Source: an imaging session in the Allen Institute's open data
# Deep in visual cortex, the blank between pictures has its own cells

In this patch of a mouse's primary visual cortex, some of the busiest neurons do their work when there is nothing to see. The mouse was watching familiar pictures flash on and off. Ninety-six excitatory cells answered the pictures and supplied half of all the recorded activity. Just 36 others, which peaked after the picture had gone, supplied almost as much, 46%, and ten of them accounted for most of that.

The two sets follow different rules. The picture cells signal which picture is present and whether it has changed, most reliably when the mouse runs. The strongest blank-screen cells depend on running far more. A handful of cells that fire when the blank runs long grew fivefold stronger over the hour, while the response to repeated pictures stayed level. Both sets lose half or more of their activity when the mouse stops to drink.

## The circuit and the experiment

Primary visual cortex receives signals from the eye through the thalamus. Its deeper excitatory cells combine this input with local inhibition, feedback from other areas and signals about the animal's state, and pass the result to the rest of the brain. The 190 cells here lay 375 micrometres below the surface, probably in upper layer 5 near its border with layer 4. They carried the calcium indicator GCaMP6f and were imaged 31 times a second.

The mouse, a four-month-old female, was head-fixed on a running disc. One of eight photographs appeared for 250 ms, followed by 500 ms of grey, over and over. When the photograph changed, a lick earned water. About one flash in 25 was left out. She had worked with these pictures in 15 earlier sessions and met omissions in three. Five minutes of grey came before and after the hour-long task, and ten showings of a 30-second film closed the session.

She ran most of the time, typically at 22 cm/s, and caught 141 of 153 changes. Then, 51 minutes in and after about a millilitre of water, she quit abruptly and answered only one of the remaining 48. She still ran for most of that time, with a wide pupil, so the same cells can be seen in an alert animal that has stopped working.

"Activity" below means the summed size of detected calcium events, in arbitrary units. This measure favours bursts and exaggerates ratios, so fluorescence values are given where they differ. All measurements come from this one session.

## Three groups divide the flash cycle

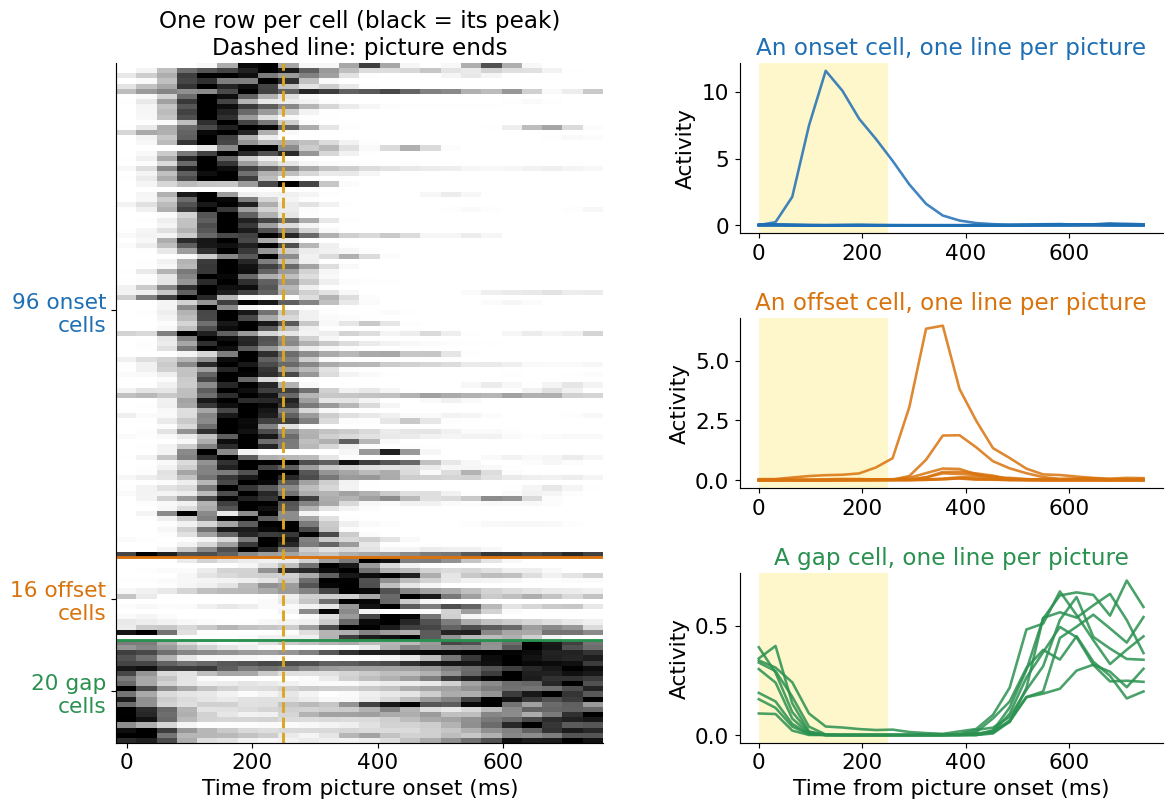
Of the 190 cells, 132 were locked to the flash cycle, and they fall into three groups by when they peak. Yellow in the figures marks the time the picture is on.

The 96 **onset cells** peaked about 160 ms after a picture appeared. They were selective: a typical cell gave 59% of its response to its best picture, where an indifferent cell would give 12.5%. They were also sparing, producing a detectable event on only about one repeat in nine of that best picture. Even so, the population's response to a single repeated flash identified the picture 95% of the time on trials held out for testing.

The 16 **offset cells** peaked about 140 ms after the picture vanished and supplied 19% of all activity. They too cared which picture it had been, and seven of them preferred the same one. Activity just after the offset still identified the departed picture 49% of the time, against a chance level of 12.5%.

The 20 **gap cells** supplied 27%. Pictures pushed a typical gap cell down to about a quarter of its level between flashes, and 16 of the 20 were suppressed by at least seven of the eight pictures. They recovered through the grey and peaked just before the next flash. Their rhythm does not come from the legs. The working mouse slowed slightly at each flash, but that habit disappeared after she quit and the gap cells cycled about as deeply as before.

Gap cells look like cells that are active by default and are interrupted by pictures. When the mouse ran in front of steady grey, these 20 supplied 60 to 70% of all activity. The probable mechanism is that each picture excites a few selective cells and also recruits broad inhibition, from which the gap cells slowly escape. Offset cells need something more specific, probably input driven by the local brightness step from one particular picture back to grey. Electrical recordings in the same task also find picture-suppressed cells with high resting rates, and find more of them in deeper layers (Nitzan and Buzsáki, 2025, Science Advances).

## A response to missing pictures grows over the hour

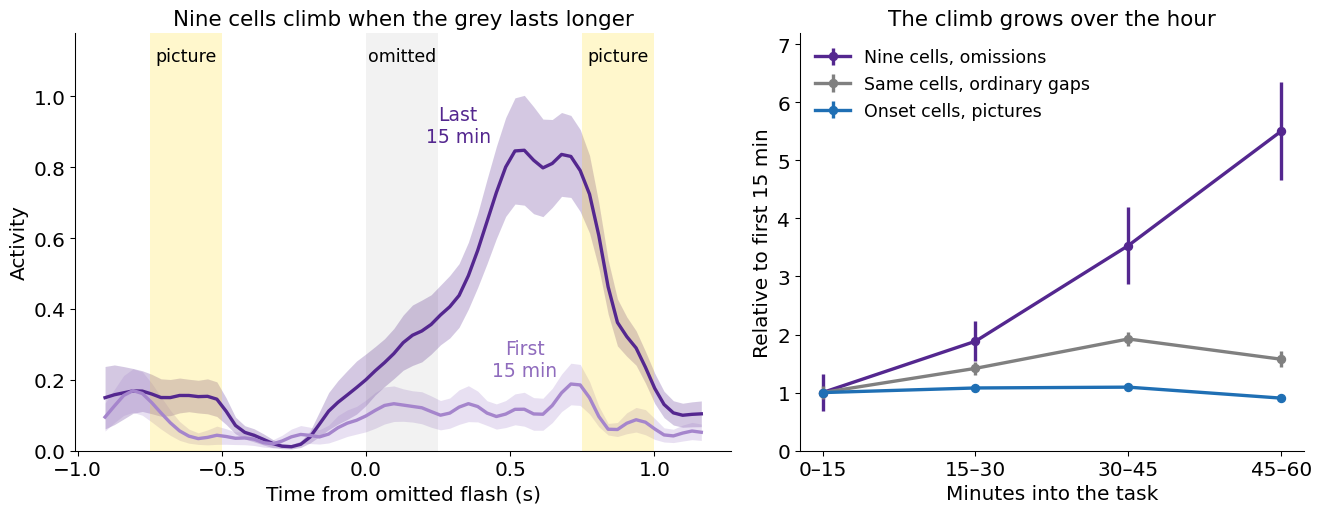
An omitted flash stretches the grey from half a second to a second and a quarter. Most cells did not react. Nine did, reaching about five times their ordinary between-flash activity, and five of those carried most of the signal. Three of the nine were gap cells, but five had no clear place in the normal cycle. Three of those five were strong responders that stayed almost silent in ordinary gaps and seemed to need a longer blank to start firing.

Their activity did not jump at the moment the picture was due. It climbed through that moment, was highest 0.5 to 0.75 s later, and collapsed when the next picture arrived. When the flashes stopped for good at the end of the task, four of these cells more than tripled their fluorescence within five seconds.

The surprise is how much this response changed. Counting only omissions during running, it was 5.5 times larger in the last quarter of an hour than in the first, and it rose through each quarter in between. Seven of the nine cells showed the growth individually. Cells picked on half of the omissions grew about five- to sixfold on the other half. Over the same period the onset cells' response to repeated pictures ended at 0.9 times its starting size.

The tissue did drift under the microscope, and these cells' resting brightness rose by up to 27%, or about 70% after removing the glow of the surrounding fibres, the neuropil. Drift is unlikely to be the whole story, however. Their activity in ordinary gaps rose only 1.6-fold, and a cell whose resting brightness did not rise grew ninefold. The growth also survived removing the neuropil.

It is tempting to say that the cortex was learning to expect the flash, but the evidence points to something plainer. The same cells were three times more active in the steady grey after the task than in the grey before it, when there was no rhythm to violate. The rest of the field rose nearly as much, 2.5-fold, and the pupil was about 40% wider in the second grey. The enlarged omission response also persisted after the mouse had quit. Within the task the pupil widened by about a fifth, although elapsed time predicted the growth better than pupil size did.

My guess is that a slow change of state raises the background excitability of the circuit, and that only a long blank frees these cells from inhibition for long enough to show it. VIP interneurons, which inhibit other inhibitory cells, are known to ramp up during omissions of familiar pictures in the upper layers (Garrett and colleagues, 2020, eLife). They could supply that release, but they were not recorded here.

## Changes stand out, even when the mouse ignores them

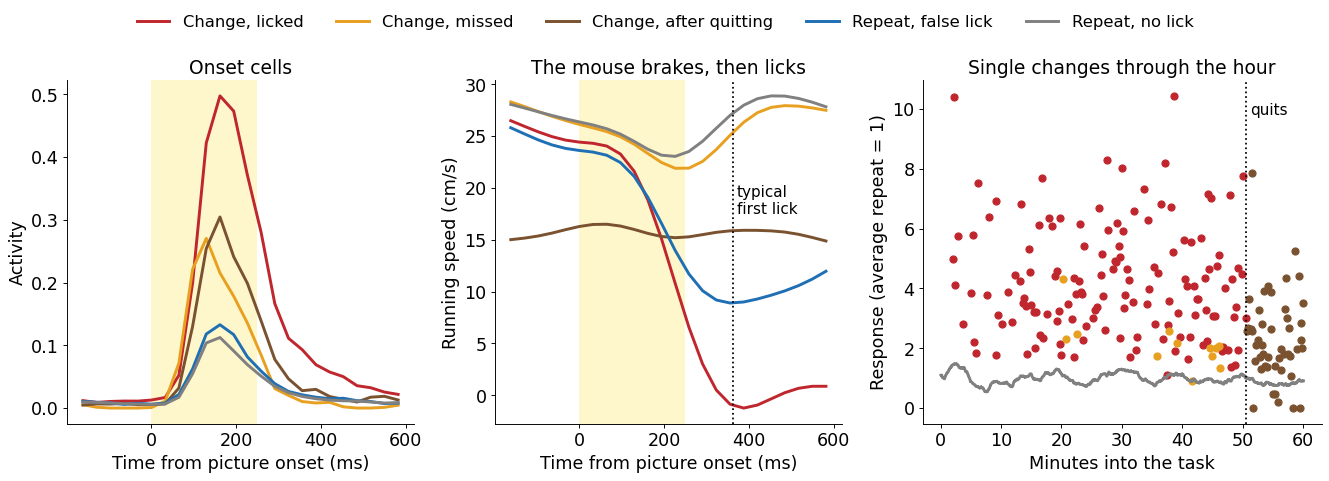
A changed picture drew 4.1 times as much activity from the onset cells as a repeated one, or two to three times as much in fluorescence. Of the 96 onset cells, 86 responded significantly more to a change and none less. About 23 cells in the field produced an event at a change, against five at a repeat. Offset cells gained only 1.5-fold. This is the familiar signature of adaptation, and a model with synapses that weaken with use reproduces it in this task (Hu and colleagues, 2021, PLoS Computational Biology).

The sequence leading to action was quick. The cells' fluorescence distinguished a change from a repeat by 100 to 130 ms. The mouse began braking at about 150 ms, had halved her speed by 220 ms, and typically licked at 360 ms. The lick is therefore a late sign of a choice that her legs had revealed 200 ms earlier. Larger cortical responses did not bring faster licks (correlation 0.01).

The twelve changes she missed while still working drew half the response of those she caught, 2.1 against 4.2 times a repeat, or about two-thirds in fluorescence. Which pictures were involved, running speed and pupil size did not explain this. Yet the two kinds of trial started out alike: 2.8 against 3.4 in the first 150 ms, then 1.8 against 4.7 in the next 130 ms. Most of the difference thus appeared once braking was under way. It could be feedback that accompanies the decision as easily as its cause.

After she quit, changes still drew 2.3 times the response to an average repeat, while repeats themselves fell only to 0.84. A third to a half of the drop in the change response could be put down to slower running, pupil size and a gradual decline over the hour. The cortex went on marking changes that the mouse no longer acted on. A plausible reading is that adaptation provides an automatic change signal, and that engagement prolongs and enlarges it.

## False licks have almost no change signal behind them

The working mouse often licked when nothing had changed. She did so on 17% of repeated flashes at which she was not already licking or drinking. If these errors were illusions of change arising here, the onset cells should have responded as if to a change. They did not. Their response on 314 such flashes was 1.07 times the average repeat, against 0.90 when she held back. That excess is reliable but tiny beside the 4.2 of a detected change. Since she braked hard for false licks too, braking alone cannot create the large change response.

The gap cells gave an earlier hint. In the quarter second before a flash that drew a false lick, they were 29% less active than usual, or 22% less after allowing for speed, pupil size and time since the last lick. Seventeen of the 20 leaned this way. No such lull preceded correct licks, so it may mark an impulsive state. This lead needs confirming in other mice.

Omissions provoked errors most of all. The mouse licked at only 5% of the omissions themselves but at 64% of the unchanged pictures that followed them. Hu and colleagues describe the same pattern, which is expected if the longer pause lets weakened synapses recover. The onset cells did recover, to 1.5 times a normal repeat. But that is no more than their response to the changes she missed, and the climb of the nine omission cells did not predict whether she would lick. No single threshold on this population's summed response explains her choices. The decision probably draws on other cells and on her sense of timing.

## Running favours the strongest blank-screen cells

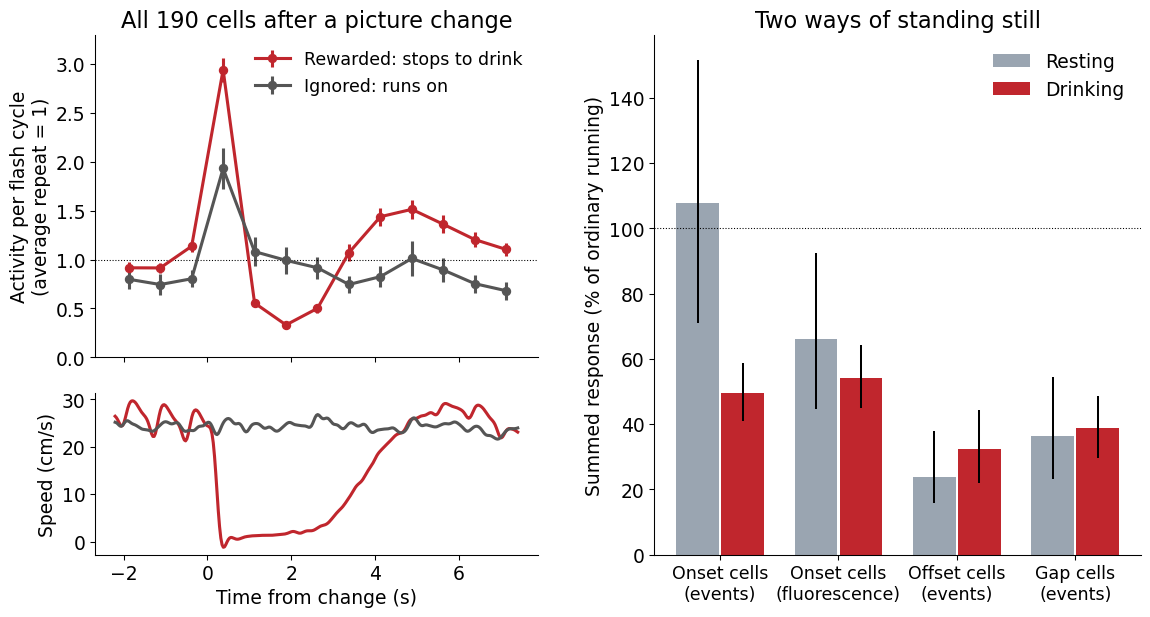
After quitting, the mouse paused 19 times without drinking, which allows the same pictures to be compared at rest and on the run (grey bars on the right, with 95% intervals). Running is known to raise visual responses in the upper layers (Pakan and colleagues, 2016, eLife). Here the onset cells' summed events showed no clear gain. At rest they gave 108% of their running response, with a range of uncertainty from 71 to 152%. In fluorescence, with the neuropil removed, they gave only 66%.

That steady event total hides a much less reliable response. At rest, a third of flashes drew no event from any onset cell, against 2% during running. A readout learned mostly during running identified the picture on only 55% of resting flashes, against 96% of running ones.

Individual cells also moved in opposite directions. Among the most active, one kept only a sixth of its response at rest while another tripled it. Part of this probably comes from the eye, which shifted sideways by about a quarter of the pupil's width during the pauses and so moved the picture on the retina. The cell that tripled also responded several times more strongly during running whenever the eye pointed that way.

The blank-screen groups lost far more. At rest, the summed activity of the offset cells fell to 24% of its running level and that of the gap cells to 36%, and both falls remained with eye position roughly matched. A few very active cells drove them. With every cell weighted equally, the offset cells fell to 56% and the gap cells did not fall at all.

Running therefore goes with more dependable answers to pictures, and with the strongest firing between them. A likely reason is that cells firing without a picture rely on the background excitation that comes with movement, whereas onset cells have a strong visual input of their own. The pauses covered fewer than a hundred flashes, so these sizes are approximate.

## Drinking quiets all three groups

The left side of the same figure follows the cells through a reward. After each rewarded change the mouse stood and drank for about three seconds. Between 1.5 and 3 s after the change, total activity was only about 40% of its usual level, although the same picture kept flashing. About 45 cells were significantly less active than just before the change, and almost none more. As she ran off again, activity overshot to 1.5 times its usual level.

This dip could be mistaken for adaptation to the new picture. But adaptation should not reverse while the picture keeps repeating, and there was no dip after 34 changes that she ignored and ran through. The eye stayed open and barely shifted, and the brain shook no more than it did during running.

Standing still may explain much of it (red bars on the right). Offset cells fell to 32% of their ordinary running level and gap cells to 39%, no lower than at rest. Onset cells fell to 49%, well below their resting total in events. In fluorescence, however, the two kinds of stop were hard to tell apart, at 54% during drinking and 66% at rest.

The pupil narrowed by about 8% during both drinking and rest, though it was wider throughout the late period in which the rests fell. My guess is that stopping, and the drop in arousal that comes with it, briefly withdraws the modulatory drive that supports these cells. This session cannot settle whether the reward, or the licking that goes with it, adds a suppression of its own.

## A film puts different cells in the lead

Fifty-eight cells had no clear response to the flash cycle, but many were simply waiting for another stimulus. Twenty-eight of them responded reliably to particular moments of the closing film, as did 86 cells overall. Only two of the 20 gap cells did, although that group still supplied 18% of the activity during the film.

Total activity was similar in the film and the task, but it was shared out differently. The typical cell doubled its activity. The 19 cells that had supplied 63% of activity in the task supplied 23% in the film, where the 19 most active supplied 47%. A cell's activity rank in the first half of the task predicted its rank in the second half well (correlation 0.88) and its task rank said almost nothing about the film (0.10).

The mouse stood nearly still during the film, which accounts for some of this. However, the cells that ignored the flashes were five times more active in the film than during her rests in the task, and about twice as active as when she stood before steady grey. The probable explanation is that a moving scene samples far more visual features than eight still pictures do, and that long familiarity has further thinned the response to those pictures. The dominance of these particular cells, including those that fill the blanks, is a property of this circuit under these flashes, in a running mouse. With another stimulus and another state, different cells take the lead.

